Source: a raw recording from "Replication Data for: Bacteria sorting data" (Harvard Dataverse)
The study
Group A Streptococcus is carried by flow, left to right, through a deterministic lateral displacement (DLD) device (device 1), a microfluidic pillar array that sorts particles by effective size. The species is non-motile, so movement is passive. Strain, flow rate and whether the bacteria were alive are not recorded.

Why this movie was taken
It is one of many clips of bacteria in the array, at the outlets and in an outlet reservoir. This one is labelled 'first Dc', probably the array section with the first critical diameter. The large fixed circles are pillars; small moving objects are inferred to be bacteria or clusters. Top: transmitted light (probably brightfield, 40X by file name). Bottom: the same frames, lightly smoothed, with static background and pillar vibration subtracted; mid-grey is no change, dark and bright are optical contrast, and faint pillar outlines are artefacts. No fluorescent marker or stimulus is recorded. The authors cropped the clip to about two pillar rows; the source is JPEG-compressed. All 209 frames are shown; frame interval, duration and pixel size are unknown (outlet videos from the same session ran at 150-200 frames/s).

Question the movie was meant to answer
What path do bacteria take relative to the pillar rows, and how do their shape and orientation behave as they pass?

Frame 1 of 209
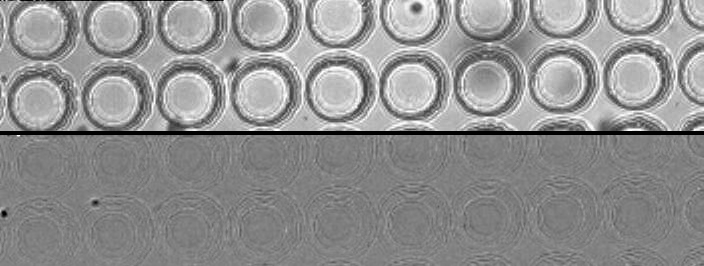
Group A Streptococcus is a spherical coccus roughly a micrometre across. It divides in successive parallel planes, and its daughters often stay joined, giving single cells, pairs, chains and clumps. It has no flagella, so fluid drag and contact with pillars set its path here. Each pillar row tilts slightly against the left-to-right flow, climbing gradually downstream. In DLD devices generally, particles below the critical diameter follow the streamlines and periodically slip across a row (zigzag). Larger ones are held too far from the pillar wall to join the stream that crosses, and are bumped along the tilt. A chain has no single diameter: its effective size depends on whether it presents its width or its length to the pillar, so rotation near pillars could decide its route. The clip tests this in what is probably the first-Dc section.

The subtracted view shows two compact dark objects, probably single cells, pairs or small clusters: one entering upstream, the other at the upstream shoulder of the second pillar of the lower row. Neither shows a clear long axis, and one frame cannot give their mode. They are not alone: several much fainter bodies also lie in the lanes, two of them in the opening between the third and fourth pillars, one above the row's midline and one below. These are probably bacteria that are smaller or out of focus. Dark patches seen only in transmitted light are probably stationary deposits.

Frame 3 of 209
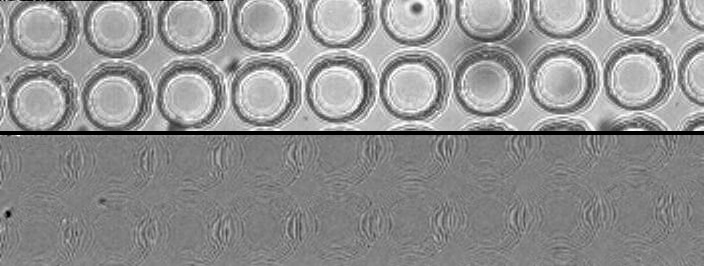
Flow carries both bacterial objects downstream, and their unequal speeds fit the uneven velocity field around the pillars. The leading one advances about one and a half to two times as far as the trailing one, rising slightly as it rounds the upstream shoulder of the lower row's second pillar. There the lane between rows narrows, so fluid probably speeds up and streamlines bend over the pillar. The trailing one creeps toward the upstream face of the first pillar, where flow probably slows as it divides. It lies above that pillar's midline, so it will probably be carried over the top, but it has not yet committed.

The leader's fading contrast probably reflects the pillar's dark rim or a change in depth; it is not evidence of a change in the cells. The trailing object looks slightly uneven by the end, but too small to distinguish a turning pair from noise. Neither has passed a full pillar, so zigzag and bump modes remain unresolved.

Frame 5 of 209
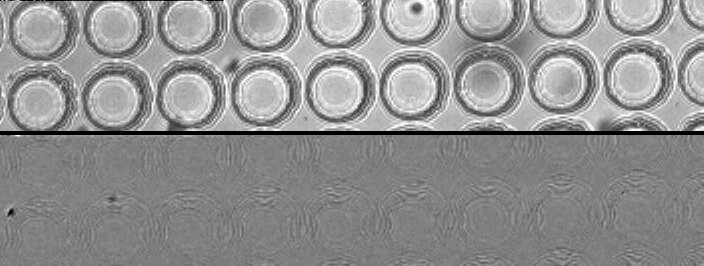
The trailing bacterial object now shows a long axis, so it is probably a pair or short chain rather than a single coccus. It goes from compact to clearly elongated, tilted upward in the downstream direction, roughly parallel to the first pillar's upper upstream face. Flow dividing at a pillar stretches fluid along the wall, and that strain probably turns the cells as one passive body. Rotation out of the viewing depth could also expose its length. It still creeps forward and rises slightly, which supports passage over the top.

The leader travels about three times as far, nearing the crest of the second pillar, where the gap is narrowest and its climb flattens. It overlaps the pillar's broad optical rim, but its centre is about half a row spacing above the pillar's centre, so by geometry it is near the middle of the gap. Wall-hugging is therefore not shown, and its downstream exit will say more about bumping or slipping. Pillar-vibration residue there makes its shape unreliable.

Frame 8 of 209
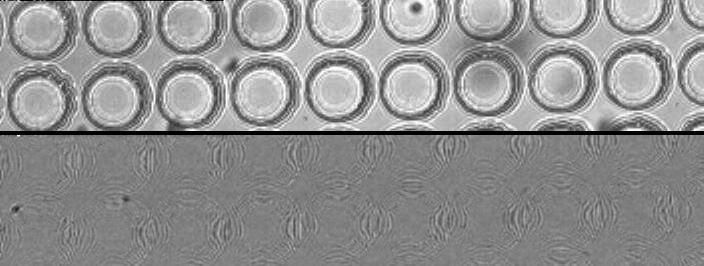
The leading bacterial object has crossed the crest of the lower row's second pillar and is beginning its downstream side. Its steps are nearly even and its path almost level, so flow through the narrowest part of the gap carries it roughly parallel to the row. It has not yet turned down into the opening before the third pillar. That turn would indicate zigzag, whereas passing over the third pillar would support bumping. It darkens again as it clears the crest, with a brief slanted outline at the shoulder; the cells may be turning, but pillar vibration overlaps it.

The trailing object moves about a third as far downstream and keeps rising along the first pillar's upstream face, strengthening the case for passage over the top. Its clear tilted axis shortens to a compact body with a faint tail. A pair or short chain may be rotating out of the image plane or changing depth, so its length is less certain than I suggested.

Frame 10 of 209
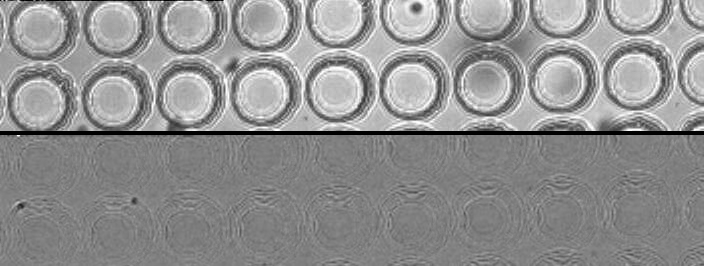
The leading bacterial object is starting down the downstream shoulder of the second pillar, following the wall's curve. Its path, nearly level over the crest, now tips slightly downward, as expected where streamlines spread into the opening beyond the gap. This dip does not yet mean zigzag: cells about to be bumped can also sag here before passing over the next pillar. It ends compact, with no long axis I can trust, so the earlier slanted outline was probably mostly vibration residue.

The trailing object is no longer creeping. It rounds the first pillar's upstream shoulder at roughly 60% of the leader's speed, up from about a third, as it probably leaves the slow flow near the dividing point for faster fluid near the gap. Its elongated body is clear again, tilted upward downstream and roughly along the wall, which restores support for a pair or short chain aligned by flow along the pillar. Passage over the top now looks very likely.

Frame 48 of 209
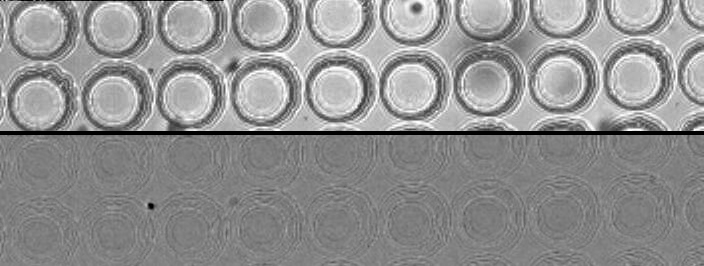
Flow carries the same two bacterial objects, whose paths are unbroken, along the upper side of the lower row, so bumping now looks more likely than zigzag. The leader sags into the opening after the second pillar without dropping through it, crosses the third pillar's crest, sags again and begins rising toward the fourth. The trailing object crosses the first and second crests and sags into the openings beyond them. Each is fastest at crests and falls to less than half that speed in openings, as expected where flow spreads.

Between the third and fourth pillars, flow separates two much fainter bodies. One climbs the fourth pillar's upper shoulder and goes over the top. The other, already below the row's midline in frame 1, creeps down the lower shoulder into the lane beneath. It may have just slipped across, but any earlier crossing is not seen.

The trailing object's axis is nearly level at the second crest, tilts down along the wall after it, then becomes compact, as expected if shear turns a pair or short chain passively. Rotation out of plane is possible.

The leader fades where it overlaps a stationary deposit and passes a faint slower body, so reduced contrast there is likelier than cell damage.

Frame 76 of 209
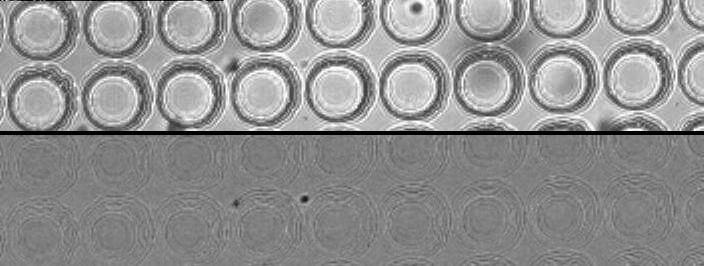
Both bacterial objects, probably still the same two, have passed over one more pillar of the lower row. Each is back in the opening beyond it, raised slightly with the tilted row rather than dropped below it. This repetition strengthens the case for bumping, although one more period cannot exclude a rare slip. Each slows to roughly half its average speed as flow probably spreads between pillars; the trailing one sags, levels and just starts rising toward the fourth pillar, while the leader's sag flattens before the fifth.

The trailing object covers a pillar spacing in about 22 frames and the leader in nearly 30, so their separation shrinks. The leader may be at a slower depth, nearer the floor or ceiling.

The trailing object's axis again tilts down along the downstream wall before turning compact, suggesting that flow repeats its rotation at each pillar. It then fades beside the deposit where the leader faded, and the leader has since darkened, favouring a local optical effect over cell damage.

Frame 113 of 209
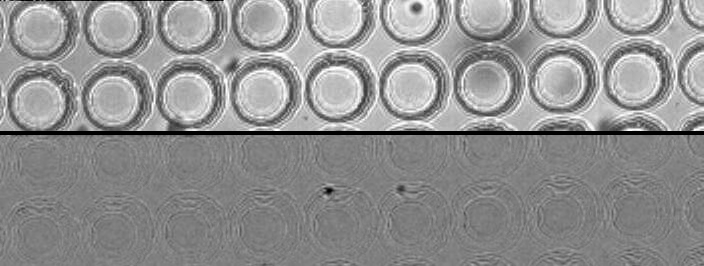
Both bacterial objects are carried over one more pillar of the lower row and climb onto the next: the trailing one passes the fourth crest and nears that of the fifth, while the leader passes the fifth and nears that of the sixth. Neither drops through the opening between, so bumping gains another period of support. Each roughly doubles its speed from opening to shoulder, as expected where flow narrows.

Both now take nearly 29 frames per pillar spacing on average. The trailing object reaches the same points about 25 frames after the leader, having lagged by about 33 at the second pillar, so its earlier gain is kept but has stopped growing. It also sags closer to the row in the opening than the leader does, where fluid is probably slower.

The trailing object goes from compact to elongated, tilted upward along the wall, then turns more level near the crest, again fitting passive rotation of a pair or short chain. A much fainter body just ahead of it, together with vibration residue, makes its outline less certain here. The leader is briefly oval with a similar tilt, perhaps a pair, before becoming compact and fading over the rim. The trailing object has darkened again beyond the deposit, supporting a local optical effect.

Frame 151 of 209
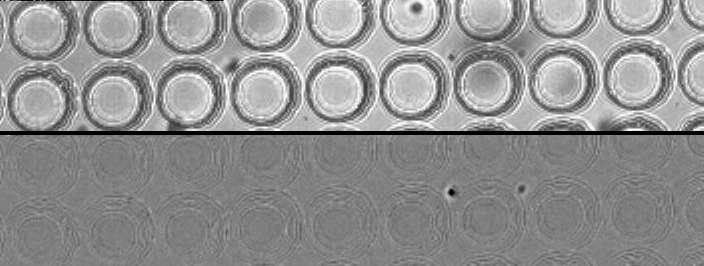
Both bacterial objects have been carried over two more crests of the lower row without dropping through the opening between them. The trailing one is now beyond the sixth pillar and the leader beyond the seventh. Each sags as it leaves the crest, then levels well above the row's midline, so bumping remains the better explanation. Both slow by about half on the way, as flow probably spreads between pillars, and their separation barely changes. In its latest opening the trailing object rides slightly higher above the row than in the one before, level with the leader's path, and moves through it faster.

The trailing object lies nearly level at the crest, tilts down along the downstream wall, then becomes compact, the same sequence as at earlier pillars. This recurrence suits a pair or short chain turned passively by shear, although a much fainter body close to its leading end may exaggerate its length at the sixth pillar.

The leader nearly vanishes over the seventh pillar's rim, beside a dark deposit, then returns as a compact body, which favours a local optical effect over cell damage. Its briefly split outline overlaps vibration residue and does not show separating cells.

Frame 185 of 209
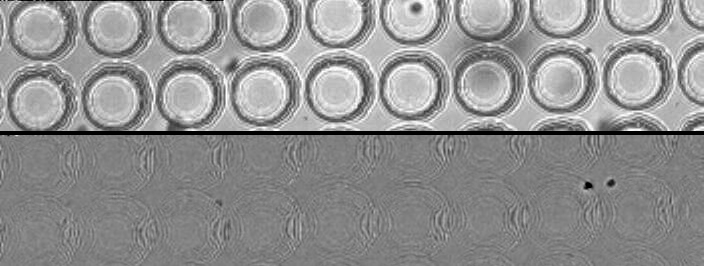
Both bacterial objects remain on the upper side of the lower row: the trailing one has crossed the seventh and eighth crests and reached the eighth's downstream shoulder, while the leader has crossed the eighth and is rising toward the ninth. Neither has dropped through the openings crossed, so bumping gains further support.

The trailing object is catching up, and their separation falls from about one pillar spacing to a third. Part of this is phase: it covers roughly three times the leader's distance over the last nine frames, crossing the crest while the leader drifts through the slower opening. But it has also advanced almost two spacings against the leader's 1.2, taking about 19 frames per pillar against 25, so it is genuinely faster here. It crosses openings faster than it did two pillars earlier while riding higher above the row, so a move onto a faster streamline probably contributes. At similar heights it still outpaces the leader, which suggests a difference in depth as well.

The trailing object again goes from level to tilted down along the wall, then compact, and it too fades over the seventh pillar, as the leader did. The leader becomes oval and tilted upward as it starts to climb, so it too may be a pair. They remain separate, with no sign of aggregation.

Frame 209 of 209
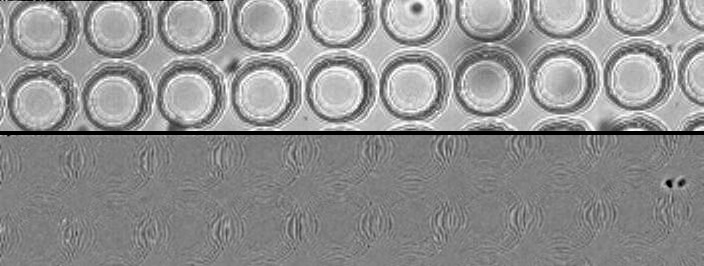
Both bacterial objects finish in the opening between the ninth and tenth pillars, still above the lower row. The leader crosses the ninth crest first and then drifts almost level toward the tenth; the trailing one clears the same crest about nine frames later, sags and levels.

Over these 24 frames their advances are nearly equal. Their separation first widens, then shrinks to about a sixth of a spacing as the trailing object leaves the fast gap and the leader sits in slower fluid. Much of this is phase, yet the trailing object still gains slightly. A clear space remains, so there is no aggregation.

The trailing object again turns from level to tilted down, then compact; the leader becomes oval, tilted upward. Both fit passive rotation of pairs or short chains.

Pillar counts alone cannot exclude zigzag, because with this tilt a slip might come only every 20-25 pillars. The stronger evidence is height: the leader ends no lower above the row than at its earlier openings, whereas a cell following level flow would lose about 4% of a spacing per pillar. A much fainter body in the lane below does lose about that much at successive openings, so bumping of the two dark objects is likely.

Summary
Group A Streptococcus has no flagella, so flow and pillar contact decide its route. In DLD generally, cells below the critical diameter follow the average flow and periodically slip across a tilted row, whereas larger ones follow the row's inclination (PMC10043002). Two dark bacterial objects, followed without a break from frame 1 to 209, ride the upper side of the lower row among several much fainter bodies. By frame 48 they are past the second and third pillars, by frame 151 past the sixth and seventh, and by frame 209 both lie between the ninth and tenth. Each passes over a crest fast, sags into the next opening, slows to less than half as flow probably spreads, then climbs again, taking roughly 19–30 frames per spacing. The trailing object repeatedly elongates and tilts with the wall before becoming compact, as a passively turned pair or short chain would. It nearly catches the leader by frame 209 without visible contact. Real times are unknown because the frame interval is not recorded.

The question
The movie answers the path well and orientation only partly. Both dark objects climb about one part in 24, matching the lower row's tilt, and neither loses height relative to the row over about eight to nine pillars. A cell following level flow would lose about 4% of a pillar spacing at each one. A much fainter body in the lane below does so: it creeps down beside the fourth pillar (frames 1–50), then sits lower against the row at each of three successive openings. Beside it, bumping of the two dark objects is likely, in agreement with the authors' label 'displaced'. It remains unproven because the flow direction is inferred and a slip might come only every 20–25 pillars. Passing near the middle of the narrow gaps, they are not visibly pressed to the walls. The trailing object tends to tilt up before crests (clearest at frames 5–10 and 107–110), lie nearly level on them and tilt down after them. Cell number, length and any effect of rotation on route are unresolved.

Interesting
1. The trailing object averages about 15% faster from frame 48 to 209. It reaches the same points 33 frames after the leader at the second pillar, 25 at the fourth to sixth and 9 at the ninth. Its late gain begins when it rides higher above the row in openings, probably on faster streamlines. At similar height it still outpaces the leader, so depth may differ too. The gain is fairly certain, its cause is not. Test: three-dimensional tracking with beads of known size.

2. The trailing object is about 1.4–1.5 times as long as wide around crests and 1.2 in openings, in step with the pillars. A short chain may reset its orientation at each pillar, presenting a repeatable effective width. Blur along the path could mimic this, but the leader, only slightly slower at crests, is less elongated there (about 1.3), and is instead oval and tilted upward in openings. Confidence is moderate for the cycle, which a nearby faint body blurs at some pillars, and low for out-of-plane rotation. Test: fluorescent chains of known length, imaged with shorter exposures and at higher magnification.

3. Neither dark object visibly sticks or breaks apart despite repeated passages through narrow gaps. Adhesion and shear-driven chain breakage may be weak here. Confidence is low with two objects and unresolved cells. Test: compare surface coatings and flow rates, counting attachment and chain lengths before and after the array.

